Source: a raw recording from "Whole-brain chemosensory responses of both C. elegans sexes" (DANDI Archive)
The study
The authors flow food, pheromone, odour, salt, osmotic and toxic cues past the nose of adult C. elegans of both sexes, in random order (each 15 s, then 45 s of buffer), and compare chemosensory responses across the brain between hermaphrodites and males.

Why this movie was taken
It is one recording of many in that collection, not chosen for what it shows, so it may be uneventful. An adult male (NeuroPAL strain) is held in a U-shaped microfluidic trap. 450 mM NaCl is delivered from 15.0 to 30.1 s, its first presentation in this recording; buffer flows before and after. Left panel: whole field, head on the right (nose up), tail on the left, mid-body out of view; green is GCaMP6s in neuronal nuclei (brighter means more calcium), magenta a calcium-insensitive red marker of neuronal nuclei. Right panel: the same head enlarged 2x, GCaMP6s alone in gray. Small specks along the body can be gut autofluorescence. Spinning-disk volumes, maximum projection of 23 planes, so nuclei at different depths can overlap; 160 frames, about 0.38 s apart, 0 to 59.77 s; 0.4 µm per pixel in the left panel. Contrast is fixed; motion and bleaching are not corrected, so movement or focus shifts can also change brightness.

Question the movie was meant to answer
Does calcium in head or tail neurons change around the high-salt delivery, and if so where, when and in which direction?

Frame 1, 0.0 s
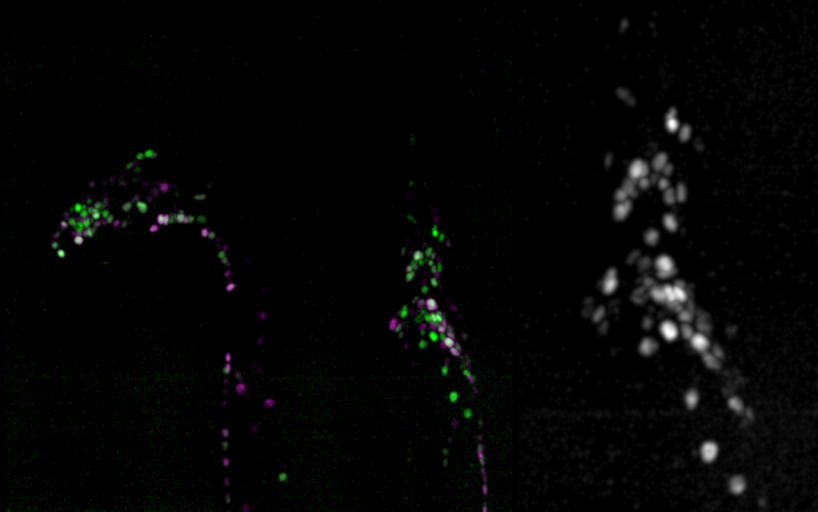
This adult male is in buffer, 15 s before the salt arrives, so its neurons are showing baseline calcium. In the head, an arch of nuclei, probably the anterior ganglion, sits ahead of a denser cluster that probably holds the lateral and ventral ganglia; the sparse zone between them fits the nerve ring, where axons synapse and few nuclei lie. Ventral cord motor neurons trail backward in single file. The crowded tail reflects male anatomy, with ray, hook and spicule neurons added to the shared phasmid and preanal circuits.

In other work, the ASE pair in the amphid organs near the nose senses NaCl, ASEL responding to rises and ASER to falls, while ASH detects noxious osmotic strength and drives avoidance. At 450 mM, salt is both a taste and a hyperosmotic stress, so both pathways could be recruited and pass activity to interneurons. The tail lies outside the nose stream, so any response there would probably arrive through the circuit or follow movement.

GCaMP6s already varies widely among nuclei, with several bright cells in the posterior head cluster and scattered bright ones in the tail. One frame cannot separate ongoing activity from reporter expression or overlapping nuclei, so each cell must be judged against its own baseline.

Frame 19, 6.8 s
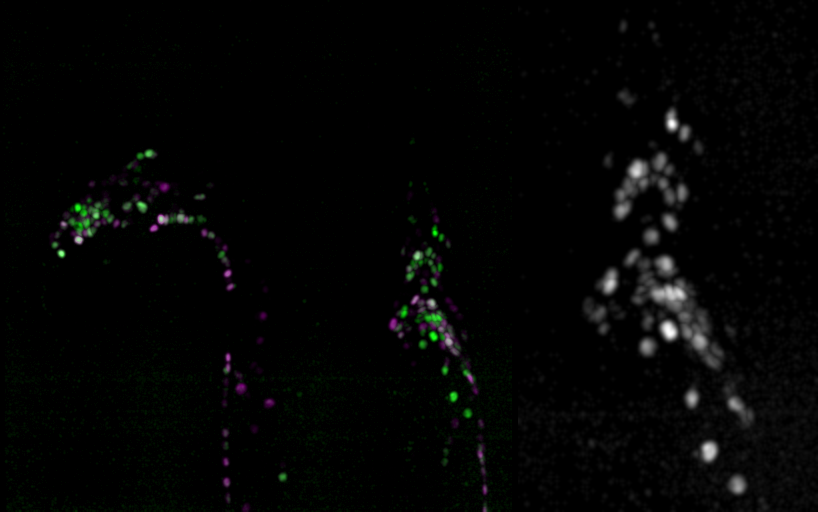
The male is still in buffer, so nothing here can be a salt response; this stretch shows how much the signal varies without a cue. The anterior arch and the crowded tail ganglia barely change. The brightest posterior nucleus looks constant too, but it sits at the top of the display range and could not show a rise.

The main shift runs along the whole body. From about 2 s, GCaMP6s falls by roughly a third in the front-edge nucleus of the posterior head cluster and in the trailing, probably ventral, row, and by half or more in some ventral cord nuclei near the tail. Between about 1.5 and 5 s, a different nucleus, on the cluster's flank just behind the nerve-ring zone, brightens about threefold and stays so. The calcium-insensitive marker strengthens in the flank nucleus and weakens in the cord and row, so the worm has probably rolled or shifted in depth, perhaps from muscle contraction. These cells are not steady references for judging the coming salt pulse.

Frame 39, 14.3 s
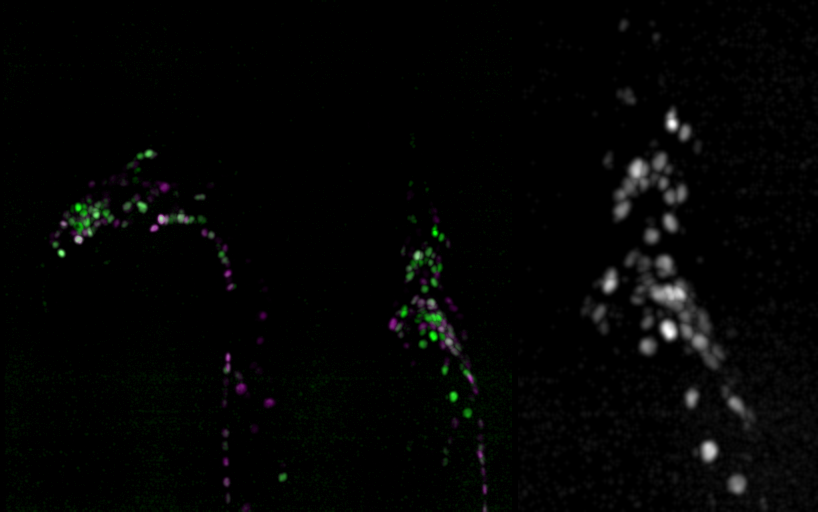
The male is still in buffer, 0.7 s before salt delivery, and no head or tail neuron shows an abrupt calcium rise of its own. The anterior arch and the crowded tail ganglia hold their levels, which is what an unstimulated circuit in a restrained worm can look like, although slow nuclear GCaMP6s sampled about every 0.4 s could miss brief, weak activity.

The slow whole-body shift goes on. GCaMP6s keeps falling in the front-edge nucleus, the trailing, probably ventral, row and some cord nuclei near the tail, reaching a low at about 12 to 13 s. The flank nucleus behind the nerve-ring zone loses half its signal, mostly from 10 to 14 s. The calcium-insensitive marker follows in each, so depth movement, not falling calcium, explains most of it. In the last half second or so the movement reverses: the marker is already climbing again in the front-edge nucleus and the trailing row, before any salt arrives. A salt response must therefore be told apart from a change that is under way at 15 s.

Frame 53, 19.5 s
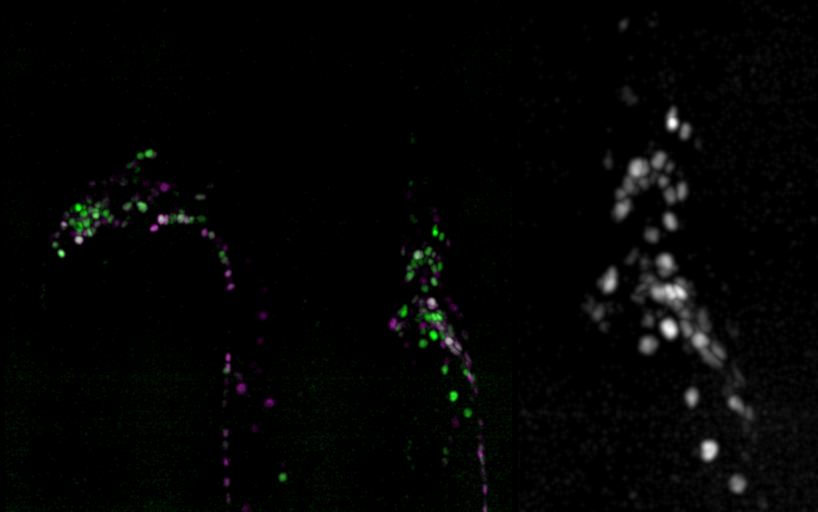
The salt has now bathed the nose for about 4.5 s, yet the male shows no clear calcium rise in his head neurons. The anterior arch stays near baseline, as do the crowded tail ganglia, which lie outside the stream.

The front-edge nucleus and the trailing, probably ventral, row gain about 60% in GCaMP6s, peak at about 17 to 18 s and are easing by 19.5 s. This looks like an onset response but is not one: the rise began at about 14 s, the calcium-insensitive marker was close to its display ceiling by 15.0 s, and ventral cord nuclei near the tail brighten in step in both channels. The worm has therefore shifted in depth again, and salt cannot have triggered a movement that started first. A plain-buffer male from the same series shows a similar swing around the flow switch.

What does begin with the salt is mechanical. From about 16 s the head nuclei creep toward the nose, by 0.2 to 0.3 µm so far, while the tail stays put. ASE or ASH could still be responding, because their nuclei are not identified here and overlap in projection could hide a modest change.

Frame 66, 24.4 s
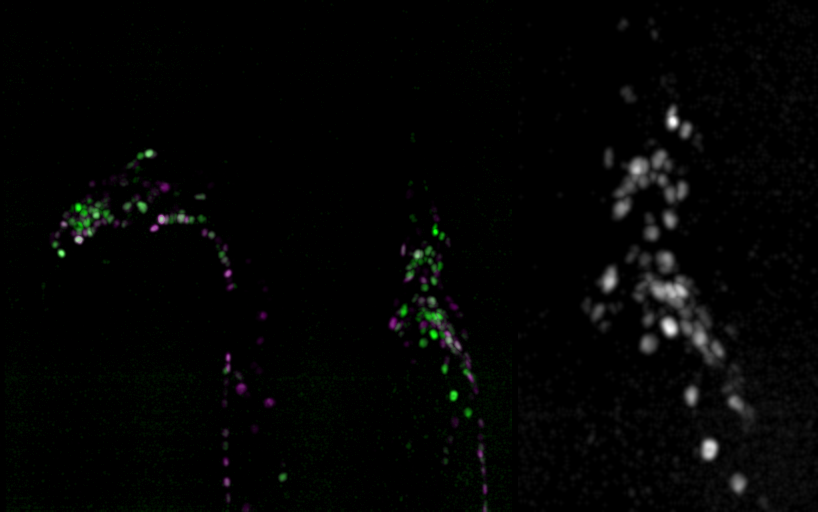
Salt still bathes the nose, and the male's head is being drawn steadily toward it: the posterior cluster has now moved about 0.6 µm and the anterior arch about 0.45 µm since delivery, while the tail has hardly moved. Osmotic water loss is a likely cause, since hypertonic NaCl dehydrates and shrinks worm tissue in other work (PMC3314593); a slow withdrawal by head muscles is the alternative.

No delayed calcium rise appears. The front-edge nucleus and the trailing, probably ventral, row go on fading from their peak at 17 to 18 s, and the cord nuclei near the tail fade with them. The calcium-insensitive marker weakens in all of these, while a nucleus on the outer flank of the anterior arch emerges from about 21 s in both channels. This reversal strengthens the reading that the worm is shifting in depth. Sensory adaptation could also make calcium fall during constant salt, but it would not dim the marker.

Most of the arch and the tail ganglia hold steady; the slight whitening of a tail nucleus mainly reflects a stronger red signal. Any ASE or ASH response therefore remains unresolved.

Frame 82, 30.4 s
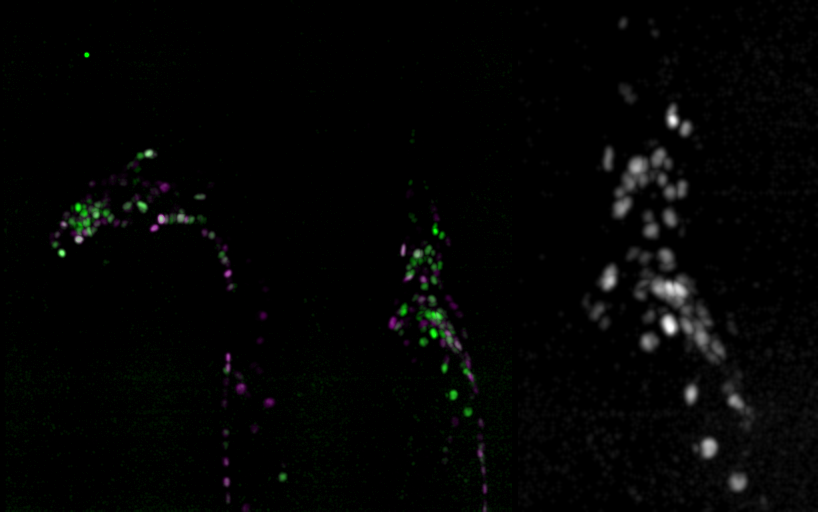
The male is at the end of the salt pulse, and the clearest response is in his tissue, not in his calcium. The posterior head cluster now sits about 0.9 µm nearer the nose than before salt, the anterior arch about 0.7 µm and the neck about 0.5 µm, while the tail has moved only about 0.1 µm. The creep has continued through the whole pulse, as expected if the head is losing water to the salt. Two other males given the same salt shift their heads by about 0.7 to 0.8 µm over the same period, and a plain-buffer male by only about 0.1 µm.

No head or tail neuron shows a convincing calcium rise over the last six seconds of salt. The nucleus on the flank of the anterior arch nearly doubles its GCaMP6s, but its calcium-insensitive marker doubles as well. The front-edge nucleus and the trailing, probably ventral, row keep dimming by about a fifth, with falling red. Depth movement remains the simpler explanation for both. The bright spot beyond the tail lasts one volume and lies outside the body, so it is not neuronal activity.

Salt ended only about 0.3 s ago, too early for nuclear GCaMP6s to reveal an ASER response to its removal.

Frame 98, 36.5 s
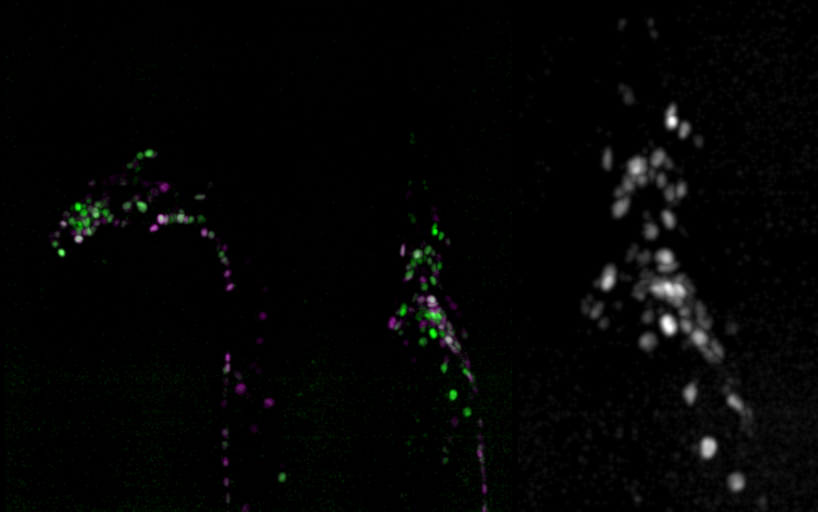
The salt has been gone for about 6 s, and the male's head stops moving toward the nose almost as soon as it leaves: the posterior cluster holds its 0.9 µm shift and the anterior arch begins to ease back. Such a prompt stop fits an osmotic pull that ended with the salt.

At about 30.8 s, a round nucleus just behind the brightest posterior one loses about a quarter of its GCaMP6s from one volume to the next and stays lower. Its calcium-insensitive marker falls by roughly half as much, and a neuron farther back steps down in both channels. The step is abrupt for nuclear GCaMP6s decay, so movement at the flow switch probably contributes, although a calcium fall is possible.

The larger rise comes later. From about 34.5 to 36.5 s the front-edge nucleus doubles its GCaMP6s, and the trailing, probably ventral, row and cord nuclei near the tail brighten with it. The marker rises in all of them, so the worm has shifted in depth again; an ASER OFF response should not lift cord neurons and red marker together. In other work ASER did not respond to salt removal after only 3 s of exposure (PMC8429449), so a weak response here would not be surprising.

The crowded tail ganglia are largely steady; the nucleus that had whitened loses red and a little GCaMP6s.

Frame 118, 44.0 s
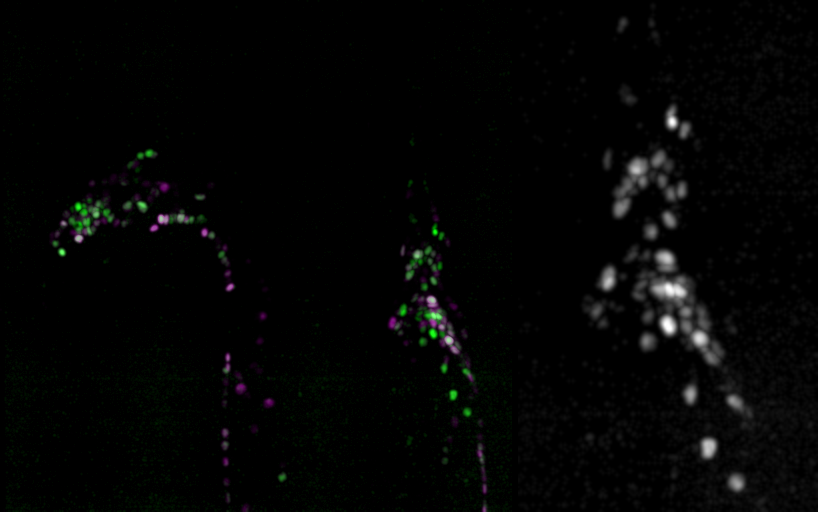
From about 7 to 14 s after salt removal, most of the male's neurons remain near baseline, and no head or tail cell shows an abrupt calcium rise. Most of the anterior arch and the tail ganglia hold steady, and the front-edge nucleus keeps roughly the level it had reached by about 37 s. His head eases back from the nose by only about 0.1 µm, so recovery is much slower than the shift during salt.

The nuclei of the trailing, probably ventral, row go on gaining GCaMP6s, by about 45% in the brightest one, in a rise that had begun just before this interval and flattens by about 44 s. A primary sensory OFF response would be expected sooner; a slow interneuron or motor change could look like this. However, the calcium-insensitive marker rises in the row too, ventral cord nuclei near the tail plateau with it, and the nucleus flanking the anterior arch dims by half in both channels. The worm has therefore probably settled at a new roll or depth, though a small calcium rise in the row remains possible.

The crowded tail ganglia give no sign of a delayed response relayed from the head.

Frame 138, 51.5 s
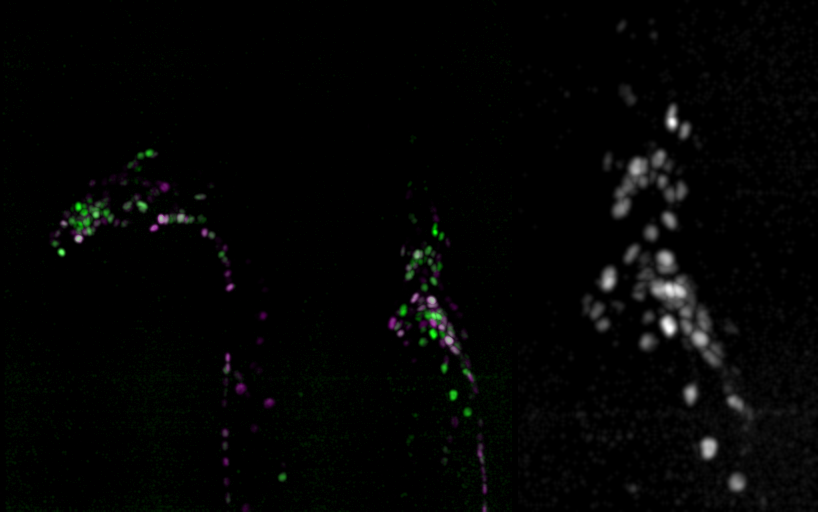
From about 14 to 21 s after salt removal, the male appears to keep rolling or shifting in depth, and no neuron shows a calcium rise of its own. The nucleus on the flank of the posterior cluster, just behind the sparse nerve-ring zone, brightens again: it edges up until about 49 s and then roughly doubles its GCaMP6s by 51.5 s. This is the same nucleus that brightened in the first 5 s of buffer, so it needs no salt to do so. A second nucleus farther out on that flank sharpens in step. The calcium-insensitive marker at least doubles in both, so they are moving into better view. The late start does not suit a direct sensory OFF response either.

The trailing, probably ventral, row starts to ease down, mainly after 50 s, and the front-edge nucleus with it. Their high level was therefore not lasting, though movement and falling calcium could both explain the decline.

The anterior arch and the crowded tail ganglia hold steady, so there is still no sign of a coordinated late response across the circuit.

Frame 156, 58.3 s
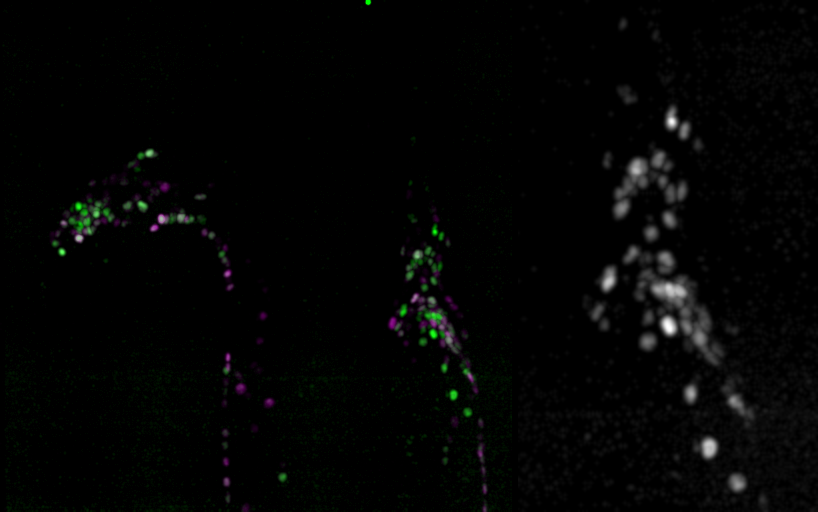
From about 21 to 28 s after salt removal, the male stays near baseline and seems to be rolling or shifting in depth again, along his whole length. GCaMP6s falls by roughly 40% in the trailing, probably ventral, row and in the front-edge nucleus of the posterior cluster, and by half or more in some ventral cord nuclei near the tail, while one neighbouring cord nucleus brightens. The calcium-insensitive marker follows each change and strengthens in faint cells on the opposite flank of the head. Falling calcium alone would not produce that paired pattern, although a small decline could be hidden within it.

Most of the anterior arch and the crowded tail ganglia hold steady. The tail nucleus that whitens gains about fivefold in red and only about a fifth in GCaMP6s.

Across the recording, the same cells wax and wane together before, during and after salt, so they show no clear salt-locked calcium response. This does not show that ASE or ASH was silent: identifying their nuclei and correcting for motion could still reveal modest responses.

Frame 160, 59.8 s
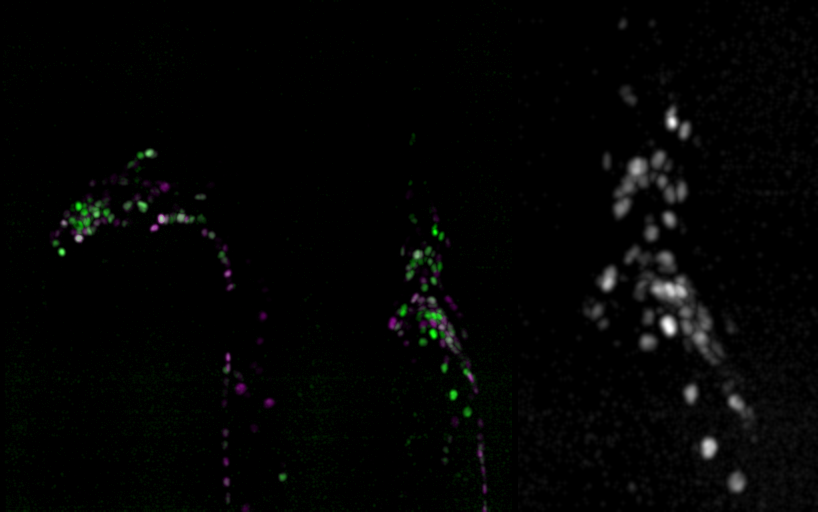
The male ends the recording in buffer, almost 30 s after salt removal, with no abrupt calcium change in head or tail neurons. The anterior arch and the tail ganglia hold their GCaMP6s levels between volumes, and the decline in the trailing, probably ventral, row and the front-edge nucleus has nearly levelled off. The flank nucleus behind the nerve-ring zone dims by about a third in both channels, so the depth movement is still going on.

His head has not fully recovered: the posterior cluster still sits about 0.8 µm nearer the nose than before salt and the arch about 0.4 µm. If salt drew water from the head, most of that effect outlasts the pulse here.

This quiet ending adds no sign of a late response passed from the head to the tail. The first 450 mM NaCl pulse leaves no calcium change that can be separated from movement, except perhaps in the round nucleus that dropped at removal and remains lower. A brief or modest response in ASE or ASH could still have been missed among unidentified, overlapping nuclei.

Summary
In other work, the male's amphid neurons detect salt at the nose: ASEL responds to rises in NaCl, ASER to falls (PMC6333676) and ASH strongly to 300 to 500 mM (PMC8429449). They pass signals through the nerve ring to interneurons and motor neurons. The tail's male-specific circuit lies outside the stream, so salt would reach it mainly through relayed activity or movement.

Here, no calcium response could be separated from movement, but the head itself responded. From about 16 s, soon after salt arrived, its nuclei crept toward the nose, reaching about 0.9 µm in the posterior cluster and 0.7 µm in the anterior arch by 30.4 s. The creep stopped when salt left and only partly reversed. The tail hardly moved.

The large brightness changes follow another rhythm. The front-edge nucleus, the trailing, probably ventral, row and some ventral cord nuclei near the tail dimmed from about 2 to 13 s, brightened from about 14 s to a peak at 17 to 18 s, faded through the salt, brightened again from about 34.5 s and dimmed after 50 s. A flank nucleus behind the nerve ring was bright at 5 to 10 s and again from 51 s; one beside the arch was brightest at 30 to 35 s. The red marker changed with GCaMP6s in each, so the worm probably rolled or shifted in depth.

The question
The movie answers this only partly. No head or tail neuron shows a clear calcium change locked to salt onset or removal. The rise near onset began about 1 s before delivery, and the later one about 4 s after removal; red and cord nuclei changed with both. The best candidate is a round nucleus behind the brightest posterior one, which lost about a quarter of its GCaMP6s at 30.8 s. Red fell by about half as much, and the step took one volume, so movement probably contributed. The crowded tail ganglia show no convincing calcium change.

Allowing for red and shared movement, a 60% change would have stood out in nearly all resolvable nuclei, a 30% change in about two thirds, and a 15% change in about a third. A large, widespread response is therefore unlikely, but modest ASE or ASH responses are not excluded: nuclei are unidentified and overlap, a few of the brightest sit at the display ceiling, motion is uncorrected, and this is a single presentation.

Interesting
1. The head moves toward the nose only while salt flows. Two other males given 450 mM NaCl moved by about 0.7 and 0.8 µm and a plain-buffer male by 0.1 µm; a 100 mM male and a hermaphrodite given odour moved about 0.25 µm. Osmotic water loss, known to shrink worm tissue (PMC3314593), is the likeliest cause; slow muscle withdrawal is the alternative. I am confident of the movement, less of the cause. Isosmotic sorbitol and paralysed males would separate them.

2. The worm's depth swings reverse just before the salt, at about 14 s, and a plain-buffer male swings near the switch too. They can mimic an onset response in GCaMP6s. I am confident that movement dominates, but small calcium changes could hide within it. Motion-corrected GCaMP6s-to-red traces from 3D tracking would show them.

3. Several head and tail nuclei keep bright GCaMP6s throughout. They could be tonically active or simply express more reporter, and the very brightest are clipped, so their steadiness is partly imposed. NeuroPAL identification, silencing those cells, and comparison with calcium-insensitive GFP from the same promoter would help distinguish these possibilities.

